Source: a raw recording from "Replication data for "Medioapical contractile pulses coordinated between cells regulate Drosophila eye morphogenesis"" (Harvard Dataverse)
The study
The authors film the apical surface of the retina in intact Drosophila pupae, through the opened pupal case, during lattice remodelling. The collection covers wild-type eyes with F-actin and myosin II reporters, laser ablation in single lattice cells, and Rho1-overexpressing eyes with one of three reporters.

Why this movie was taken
It is one of three listed recordings of AniRBD-GFP in eyes overexpressing Rho1 (per the paper, transiently with GAL4/GAL80ts; induction time not in the file). Grey is AniRBD-GFP, the Rho-binding domain of Anillin, a sensor of active Rho1. Each ommatidium has four central cone cells and two primary pigment cells, framed by secondary (edge) and tertiary (corner) lattice cells and bristles; nothing is labelled in the frames. No stimulus during the recording is listed. Pupal age is not in the file (the paper's measurements are at 28 h after puparium formation). 63x confocal, 175 frames about 7.3 s apart, about 21.2 min, 0.086 µm per pixel. One plane per time point, probably a projection of a thin apical stack. The brightest spots are clipped, and a bright spot need not mean active Rho1. Brightness can change with bleaching or focus and is not comparable between movies. The deposit has no unperturbed control for this sensor.

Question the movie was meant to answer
When Rho1 is overexpressed, where is the active-Rho1 sensor at the apical surface, and does its distribution or intensity change over time?

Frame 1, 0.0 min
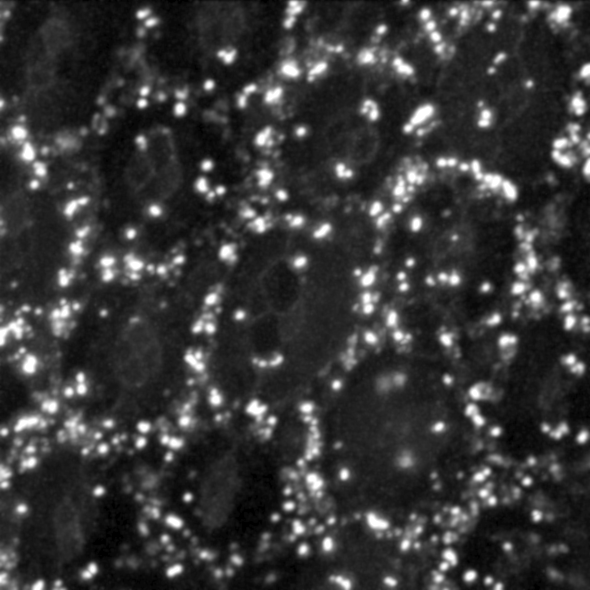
The pupal fly retina is an epithelium in which each ommatidium's four cone cells and two enclosing primary pigment cells sit within a shared lattice of secondary and tertiary pigment cells and bristles. As the eye matures, lattice cells narrow and adjust their contacts. In this and other epithelia, GTP-bound Rho1 drives such changes through Rok, which activates myosin II, and Diaphanous, which assembles actin. Those networks can contract in pulses across the apical surface or along junctions. AniRBD-GFP binds active Rho1, so recruitment to membrane or cortex should show where signalling occurs; here, excess Rho1 tests whether that pattern is altered.

At this first time point, the sensor is mostly in compact puncta, crowded in the lattice bands around ommatidia and sparser over the primary and cone cells. The authors report that this sensor forms aggregates, mainly in lattice cells, when Rho1 is overexpressed, and these round bodies fit that description; some could be vesicles or Rho1-rich membrane foci. Cone cell borders carry only faint signal in several ommatidia. Two sensor-poor ovals framed by such borders in the central ommatidium are probably single cone cells. Neither continuous junctional cables nor a clear medioapical meshwork stands out. Weak, diffuse signal probably includes unbound sensor. One frame cannot reveal pulsing, and without a control the pattern cannot be attributed to Rho1 overexpression.

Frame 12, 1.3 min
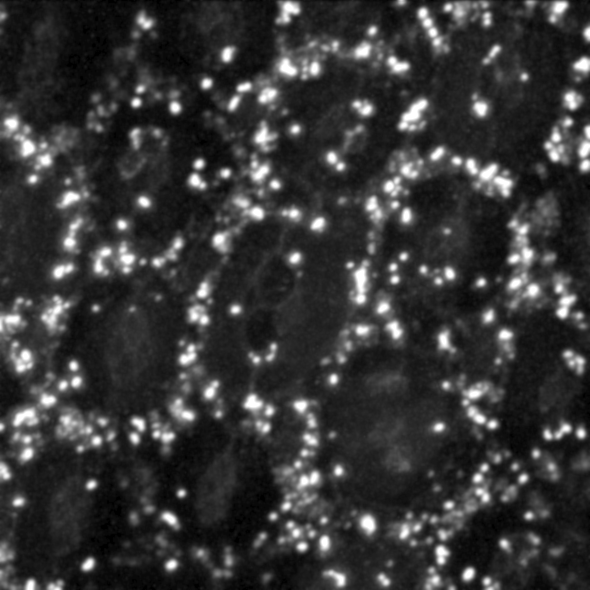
Single cone cells give the clearest change: each gathers sensor along its border while that border closes in. In the upper ommatidium, one cone cell's loop narrows from about 1.4 to 0.6 µm in radius between 0.2 and 1.3 min as its border signal rises by roughly 70%, ending as a bright bar. In the upper-left ommatidium, one loop brightens and narrows over the same minute while the adjoining cone cell stays faint. Cortical Rho1 activation with apical contraction would look like this, and activated myosin II is known to shrink cone cell apices (PMC5443664). A tapering apex moving through the imaged layer is the main alternative, although the bodies beside the upper loop keep their brightness.

Lattice cells keep most of their sensor in the same crowded puncta, with no visible wave or coordinated rise across a cell's apex. Individual puncta can be followed as they jostle: a short row beside the central ommatidium's cone cells regroups, and clusters along the lattice bands loosen or pack by fractions of a micron, as expected of aggregates or vesicles. Two hazy patches over the large lower ommatidium dim and spread, probably bodies out of focus.

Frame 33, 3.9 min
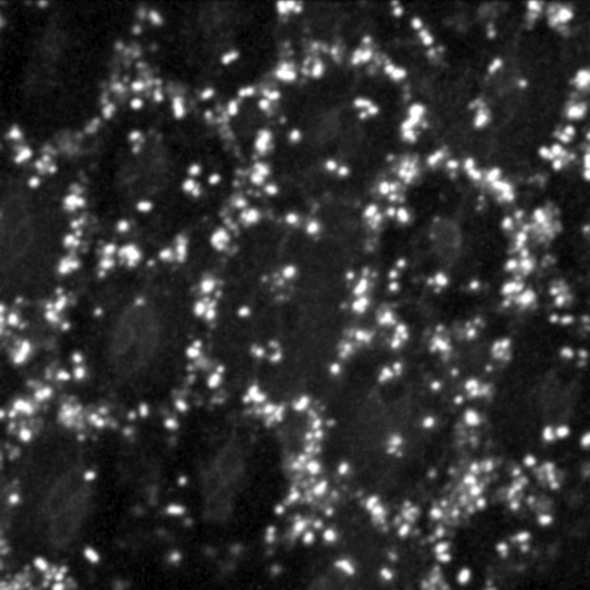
Cone cells go on changing one at a time. The upper and upper-left loops are gone by about 1.9 min, so each bright phase lasted only a minute or two. In the central ommatidium, the upper sensor-poor cone cell then closes: fine puncta line it from about 1.7 min, its dark interior shrinks from about 3.5 µm² at 1.3 min to nothing by 2.2 min, and a compact cluster of puncta remains from 3.0 min. The sensor-poor cell just below keeps about 6 µm² until 2.7 min and fades only afterwards, so a uniform depth shift cannot explain the first closure. In the right ommatidium, a ring appears around one cone cell by 3.2–3.9 min. A brief apical contraction with Rho1 recruitment could do this, but so could domed apices crossing the imaged layer at different moments.

In the large lower ommatidium, the two hazy patches resolve into puncta between 2.2 and 3.9 min, more simply explained by bodies coming into focus, since hazy lattice patches on the right sharpen too. Lattice cells keep their crowded, jostling bodies with no coordinated apical pulse; their outlines are not resolved well enough to judge narrowing.

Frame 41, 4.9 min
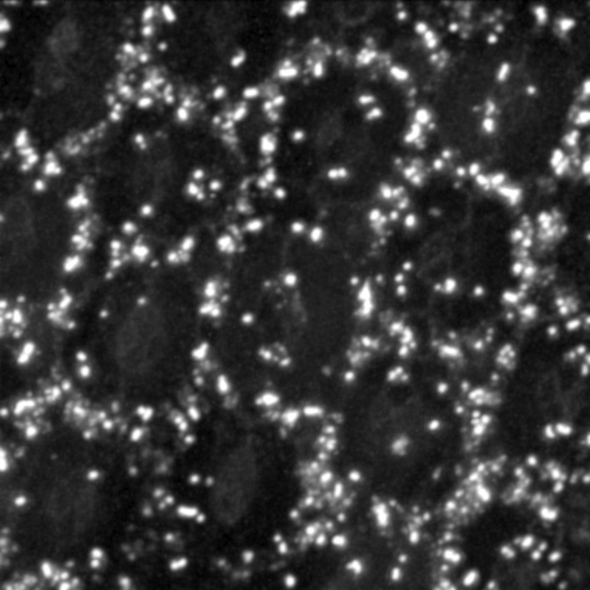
The retina keeps its sensor in long-lived bodies for most of this minute, then the tissue as a whole shifts in depth. Until 4.8 min the lattice puncta only regroup locally; above the large lower ommatidium, for example, several draw into a short arc without brightening of the surrounding apex. Between 4.8 and 4.9 min, puncta in many ommatidia jump together by about 0.2 µm, several previously hidden ones appear among the lower-left cells, and the dim background of the outermost tissue brightens, nearly doubling toward one corner, while the centre changes little.

In the same step, the ring around one cone cell of the right ommatidium gives way to a network of thin cone cell borders, the lower ommatidium's separate bodies merge into one patch, and the outlines of the lower-left cone cells blur to an even disc. So sudden a change across so many cells points to a curved epithelium moving relative to the imaged layer, or to refocusing, rather than to puncta fusing or cortical Rho1 switching. It also shows that depth alone can replace a ring with a border network. No lattice cell shows an apex-wide sensor pulse.

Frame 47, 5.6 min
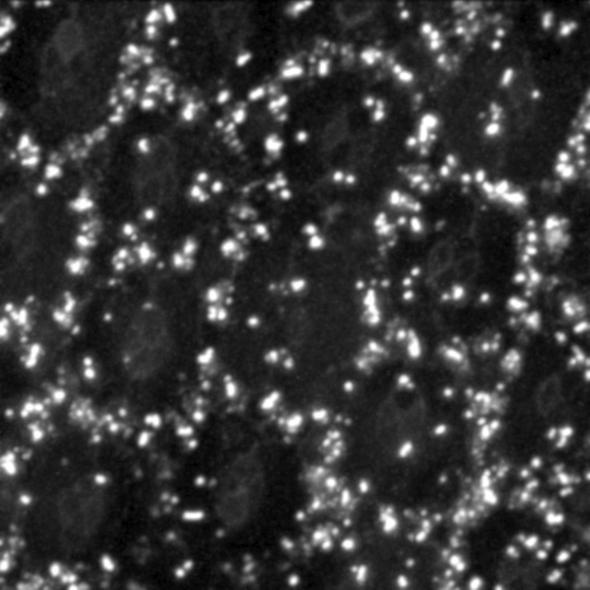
The epithelium stays at the depth it reached at 4.9 min: the brighter outer tissue and the newly visible puncta persist to 5.6 min, so this was a lasting shift and not a brief excursion. At this depth the cone cells show faint borders, with thin outlines in the left and lower-left ommatidia by 5.0–5.1 min and the network in the right one holding steady. The quick change in separate ommatidia argues against cortical Rho1 switching off and on. The borders probably hold a small, steady sensor pool, but they cannot show whether it is bound to active Rho1.

In the large lower ommatidium, the cone cells' patch tightens by about 5.2–5.4 min into a short, compact body, perhaps two touching vesicles or aggregates, while the round sensor-poor area becomes better outlined. Haze in the central ommatidium's cone cells instead fades after 5.2 min, as expected if bodies lie at different depths, although local transport could contribute. Lattice cells only regroup their puncta; above the lower ommatidium, several gather into a short bar. No apex-wide pulse accompanies this.

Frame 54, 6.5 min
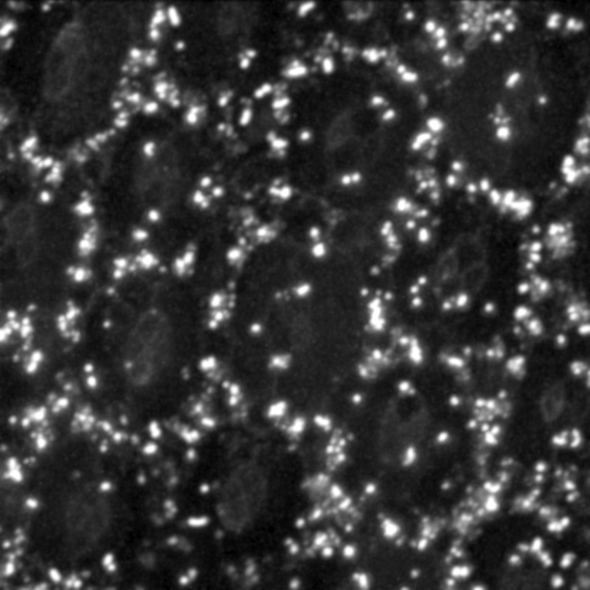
The cone cells hold a small, fairly stable border pool of sensor, now resolved best in the right-hand ommatidium, where thin closed loops outline individual cells by 6.3–6.5 min. The left and upper-left ommatidia also sharpen, while the lower-left stays a diffuse disc. Uneven clarity across neighbours fits a tilted or slowly shifting epithelium better than Rho1 switching on, although weak junctional Rho1 activity could sustain this pool.

The whole retina glides about 0.5 µm, carrying lattice, primary and cone cells together, so this is tissue movement, not lattice remodelling. Against that shared drift, some bodies move independently: two neighbouring bodies low in the central ommatidium close into one compact group, and a lattice cluster at the far left spreads into a short chain. These rearrangements suggest vesicles or aggregates moving or being jostled in the cytoplasm. No lattice cell shows an apex-wide sensor pulse or clear narrowing.

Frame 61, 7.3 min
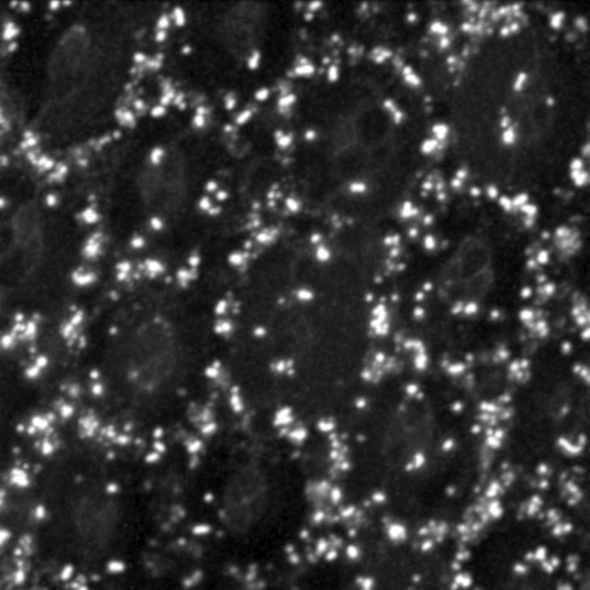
Lattice cells still hold most of their sensor in persistent bodies that cluster and separate without an accompanying apical pulse. Between the left and central ommatidia, one compact lattice cluster parts into two groups by 6.8 min and stays split. Low in the central ommatidium, the group that had closed up by 6.5 min opens into a short row of bodies. That reversal argues against fusion and fits vesicles or aggregates that touch and separate, perhaps through cytoskeletal transport or jostling.

The left ommatidium's cone cells lose their smooth outline over the interval, leaving faint, broken borders with fine puncta by 7.3 min, while similar small puncta emerge in the surrounding primary cells. The right ommatidium's cone borders stay clear, but the small loop at the far right fades. This unevenness again favours local changes in depth, although local loss of cortical Rho1 activity cannot be excluded. Lattice and ommatidia drift together slightly, with no clear lattice narrowing.

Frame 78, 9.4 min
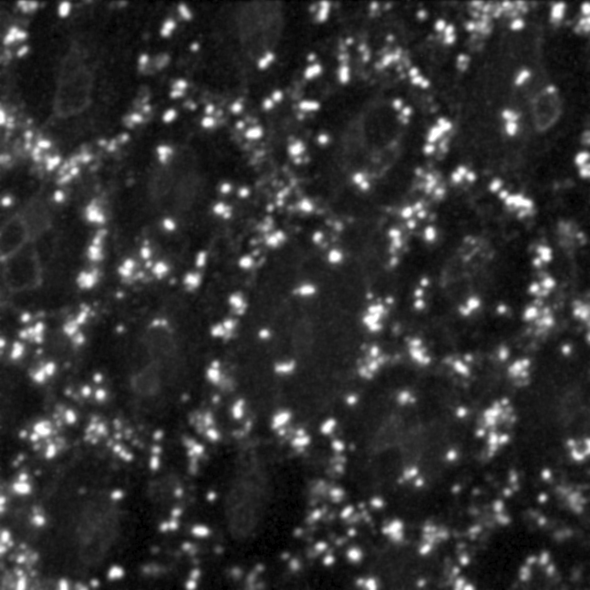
Lattice cells at the corner between the upper-left, upper and central ommatidia show the clearest local change so far. From about 8.3 min, many fine, dim puncta fill a sparsely marked gap there, and by 9.4 min they link the clusters above and below, raising the local signal by about half. A local rise in Rho1 activity is possible, but the signal stays granular, with no spreading apical meshwork, and lattice outlines are too poorly resolved to judge contraction. Small vesicles or aggregates moving apically or rising into the imaged layer seem likelier. The upper-left tissue also shifts more than the right side, which favours uneven tissue movement or tilt.

Cone cells change singly. In the upper-right ommatidium, one cell's loop emerges from about 8.4 min and its border brightens steadily to 9.4 min, while the bodies beside it stay put. In the right ommatidium, one cell's loop fills with fine puncta from about 8.3–8.5 min and is a granular cluster by 9.3 min. A border also brightens at the far left. Brightening that differs between adjoining cells could be local cortical Rho1 activity; domed apices crossing the imaged layer at different moments remain the alternative. In the upper ommatidium, a sensor-poor cone cell widens, and one elongated body resolves into two by about 8.2 min.

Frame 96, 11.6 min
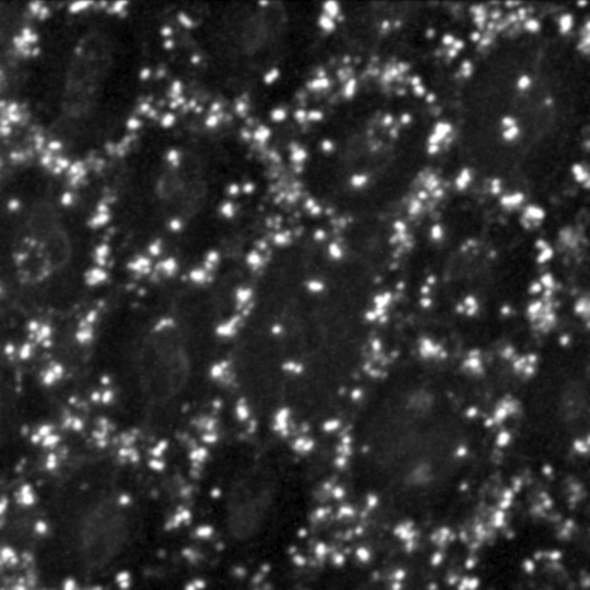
Cone cells complete the changes that had begun in single loops. In the upper-right ommatidium, the bright loop narrows from about 1.3 to 0.8 µm in radius between 9.4 and 10.1 min while its border brightens further, collapses into a short bar by 10.4 min and is gone by about 11.3 min. At the far left, one cone cell's border breaks into a cluster of puncta by about 10.8 min, yet the adjoining cell keeps a thin loop with a dark interior through 11.6 min. In the upper ommatidium, the sensor-poor cell becomes lined with puncta from about 10.5 min and is nearly filled by 11.6 min. Brief apical contraction with Rho1 recruitment, leaving aggregates or endocytosed membrane behind, could explain the sequence. So could domed apices crossing the imaged layer, but neighbours within one ommatidium do not change together.

In the large lower ommatidium, puncta revert to two hazy patches from 10.1 min, probably by defocus. Lattice cells at the corner between the upper-left, upper and central ommatidia keep their fine puncta, packed into a denser granular patch by about 10.1 min and still there at 11.6 min. A brief Rho1 pulse should have faded, so lasting vesicles or aggregates remain likelier, though sustained activity is possible.

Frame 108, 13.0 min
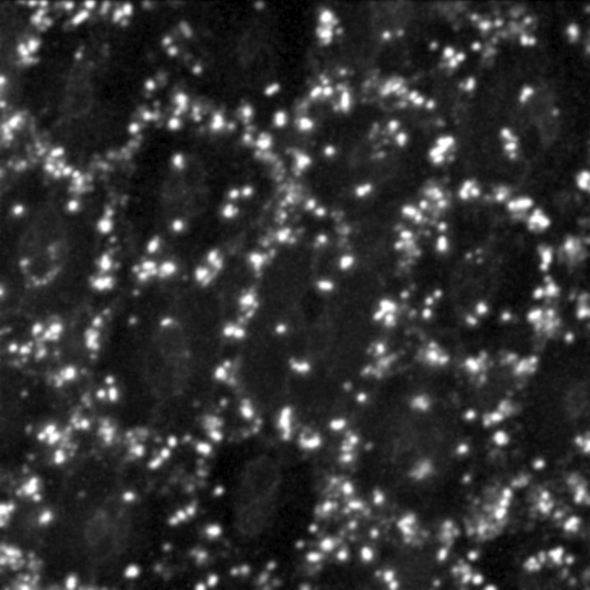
Lattice cells keep their sensor in persistent bodies that rearrange locally, while the retina drifts slightly as a sheet. The granular patch at the corner between the upper-left, upper and central ommatidia is still there, more than three minutes after it built up. That further weakens the reading as a brief Rho1 pulse, though sustained activity remains possible. Along the band between the upper and right ommatidia, crowded puncta spread into more separate groups without the apex brightening.

In the far-left ommatidium, a second cone cell now repeats what its neighbour did: its border thickens from about 11.8 min, closes in, and by 12.8–13.0 min encloses bright granules above a beaded arc. Two adjoining cone cells passing through the same change a minute or two apart could be sequential apical pulses, or rounded apices reaching the imaged layer in turn. In the central ommatidium, the upper cone cell that had filled with puncta early on is sensor-poor again from about 12.1 min and widens to about 3 µm², so that closure was reversible. The right ommatidium's fine puncta fade as thin borders emerge in the lower-left one. In the large lower ommatidium, the two hazy patches tighten again into compact bodies, best explained by focus.

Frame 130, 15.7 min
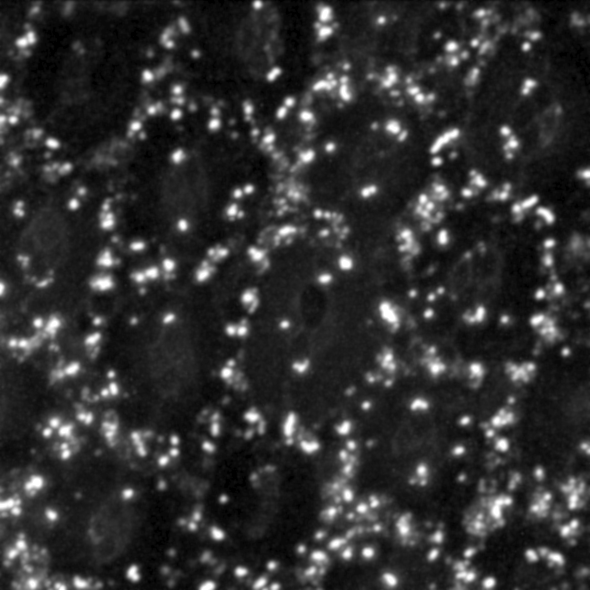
A cone cell in the lower-left ommatidium goes through the same closing sequence seen elsewhere. Its loop stands out at 13.3 min, gains bright granules by about 14.0 min, narrows into a small ring by 14.5 min and then a beaded arc, and ends as two bodies by 15.7 min, while the rest of that cone cell cluster keeps its diffuse, faintly outlined signal. A single-cell pulse of cortical Rho1 with contraction would explain why the neighbours are spared; a rounded apex cut progressively nearer its tip remains possible. Meanwhile the central ommatidium's sensor-poor cell widens from about 3 to 5 µm². Borders return in the right ommatidium from about 13.9 min and in the upper-right one by 15.7 min, and outlines emerge at the top edge by 15.2 min.

Lattice cells continue to rearrange long-lived sensor bodies. A compact cluster between the upper and upper-right ommatidia loosens by about 14.4 min and draws out into a short curved row with a separate body by 15.7 min. Touching vesicles or aggregates being moved or aligned, perhaps along cytoskeleton, would explain this, because the surrounding apex does not brighten. The granular corner patch persists for a sixth minute, and the upper-left lattice blurs.

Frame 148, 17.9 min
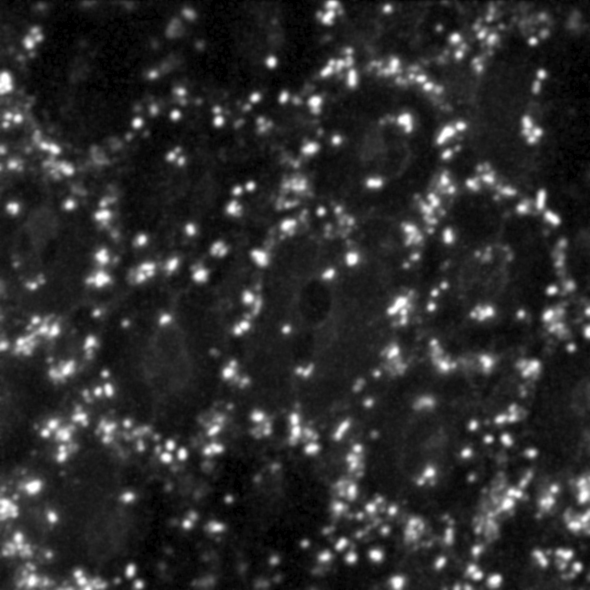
Lattice cells keep their sensor in discrete bodies that move on their own. At the outer corner of the right ommatidium, one rod-like body, or a tight pair, swings from lying along the lattice band to nearly upright between about 16.4 and 17.5 min, while its neighbour stays oblique. Such pivoting fits a vesicle or aggregate being pulled or jostled better than Rho1 activity spreading through cortex. The granular corner patch thins along its upper part, as puncta in the adjoining upper-left tissue also dim, so a depth change is likelier than Rho1 switching off.

In the central ommatidium, the upper sensor-poor cone cell widens further, to about 6.6 µm², and a second sensor-poor area reappears below it by about 16.9 min, restoring the paired pattern seen at the start of the recording. A round sensor-poor area also emerges above the right ommatidium's cone cells by about 17.2 min, probably in a primary cell. It excludes even the diffuse sensor, so a nucleus or large vacuole entering the imaged layer is plausible. The cone borders below give way to puncta, while a hazy patch and faint arc appear in the upper ommatidium, possibly through uneven depth.

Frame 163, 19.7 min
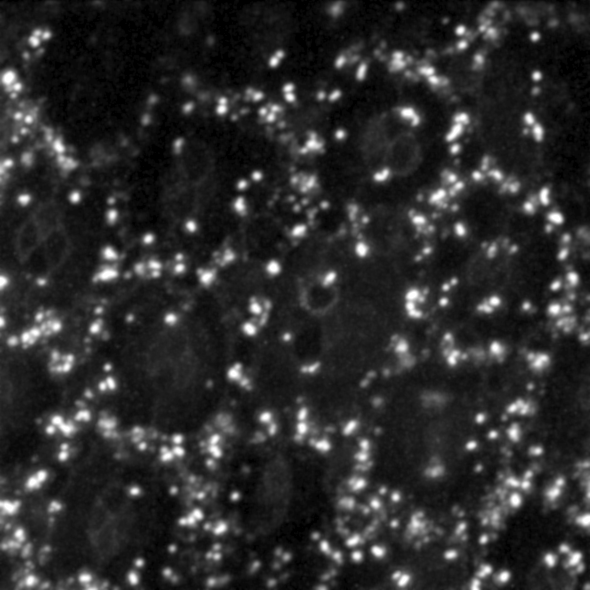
Cone cells show a focused single-cell change: in the central ommatidium, sensor lines the upper sensor-poor cell, first as a partial arc by about 18.8–19.1 min and then as a nearly closed, brighter ring by 19.7 min. The dark interior shrinks from about 6.6 to 1.1 µm², mostly because the lining thickens inward; the ring's outer radius stays near 1.4 µm. The sensor-poor area just below keeps about 5–6 µm² throughout, and the primary cell signal around them does not change, so a uniform depth shift does not explain the closure. Rho1 recruitment to the apical cortex would, and so would a rounded apex of this cell alone rising into the imaged layer. The movie cannot separate these, since it shows one plane.

Thin cone cell loops also emerge in the far-left, upper and upper-left ommatidia, while bodies in the large lower one blur to haze, so some depth shift is happening as well. Lattice cells still rearrange discrete bodies. The granular corner patch breaks into scattered puncta by 19.7 min, and a compact cluster right of the central ommatidium opens into a C shape. No lattice apex visibly brightens throughout.

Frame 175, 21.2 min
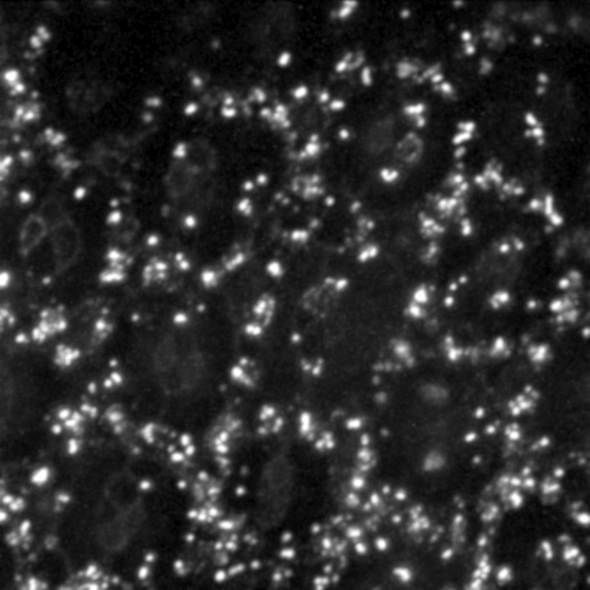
Cone cells repeat the closing sequence at the end of the movie. In the central ommatidium, the ring turns beaded by about 20.5 min and its interior fills with fine puncta, leaving a granular patch at 21.2 min, while the sensor-poor area below shrinks and fades to a faint trace. The same cell position showed the same sequence in the first three minutes, then reopened, so the change recurs. In the upper ommatidium, one cone cell's loop narrows from about 1.4 to 0.9 µm in radius between 20.0 and 21.2 min as its border brightens by about 70% and puncta appear inside, while the next cone cell stays an even disc and a body beside it keeps its position and brightness. Apical contraction with cortical Rho1 recruitment fits this well. A domed apex sectioned toward its punctate cap fits too, and the dimming outer tissue suggests the imaged depth is drifting. In the far-left ommatidium, thin cone borders sharpen without closing.

Lattice cells again only rearrange bodies: the C-shaped cluster closes into a compact group. The movie therefore ends with sensor mostly in persistent puncta and no resolvable apex-wide Rho1 pulse in lattice cells; without a control, whether excess Rho1 produces this pattern remains open.

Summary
In the pupal retina, lattice cells remodel around ommatidia of cone and primary pigment cells; in related epithelia, active Rho1 drives such change through Rok, myosin II and Diaphanous. Here, lattice cells hold most of the sensor in crowded, long-lived bodies from 0 to 21.2 min, matching the aggregates the authors report. The bodies cluster, separate and pivot (a lattice rod at 16.4–17.5 min). One lattice corner gained fine puncta from 8.3 min, kept them for over six minutes, then largely lost them by 19.7 min. Single cone cells changed more: a faint border loop brightened and usually narrowed within one to two minutes, then ended as a bar or puncta. This happened in the upper and upper-left ommatidia (0–1.9 min), central (1.7–3.0 and 18.8–21.2), upper-right (8.4–10.6), far-left (9.4–13.0), lower-left (13.3–15.7) and upper again (20.0–21.2), with adjoining cells often out of step. It could be pulsed apical Rho1 activity and contraction, or rounded apices crossing the imaged layer. A lasting depth step occurred at 4.8–4.9 min, and the tissue drifted about 3.4 µm in all.

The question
Partly. The sensor is mainly in lattice puncta, with fewer in primary and cone cells and a weak cone cell border pool (0.0, 9.4, 15.7 and 21.2 min). No continuous junctional cable, medioapical meshwork or apex-wide lattice pulse is visible, though clipped bodies could hide weak ones and lattice outlines are too poorly resolved to measure narrowing. Distribution does change locally, most clearly in the asynchronous cone cell loops. Overall brightness falls by about a fifth and the clipped fraction by about two thirds, interrupted by a rise at the 4.9 min step; the other two recordings dim too, so bleaching and focus are likelier than falling Rho1 activity. Puncta need not mark active Rho1, and without a control nothing here can be attributed to overexpression.

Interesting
Cone cell loops close one cell at a time. In the central ommatidium one cell's dark interior shrinks from about 6.6 to 1.1 µm² while the area below keeps 5–6 µm² (17.9–19.7 min), and another of the three recordings shows similar sequences. Earlier work saw no significant difference in a Rho1 sensor among ommatidial contacts (PMC5443664, data not shown), so brief single-cell pulses would be new. Confidence is good that the loops change singly, low that Rho1 causes it. Fast z-stacks with a membrane marker, myosin II and a Rho-binding-deficient sensor would decide.

The central ommatidium's two sensor-poor ovals are there at 0.0 min, give way to puncta and even signal by about 4–6 min, and return at 12.1 and 16.9 min. They are probably cone cell apices, because thin borders frame them, though a nucleus or vacuole is possible. A membrane and nuclear marker would tell.

Several ommatidia keep a compact body or group near each end of the cone cell cluster (0.0, 9.4, 21.2 min). This may be an anchored compartment near cone–primary contacts. I am fairly sure of the arrangement, but not its identity. Co-imaging junction, endosome and lysosome markers, with a sensor-free eye to exclude autofluorescence, would test it.

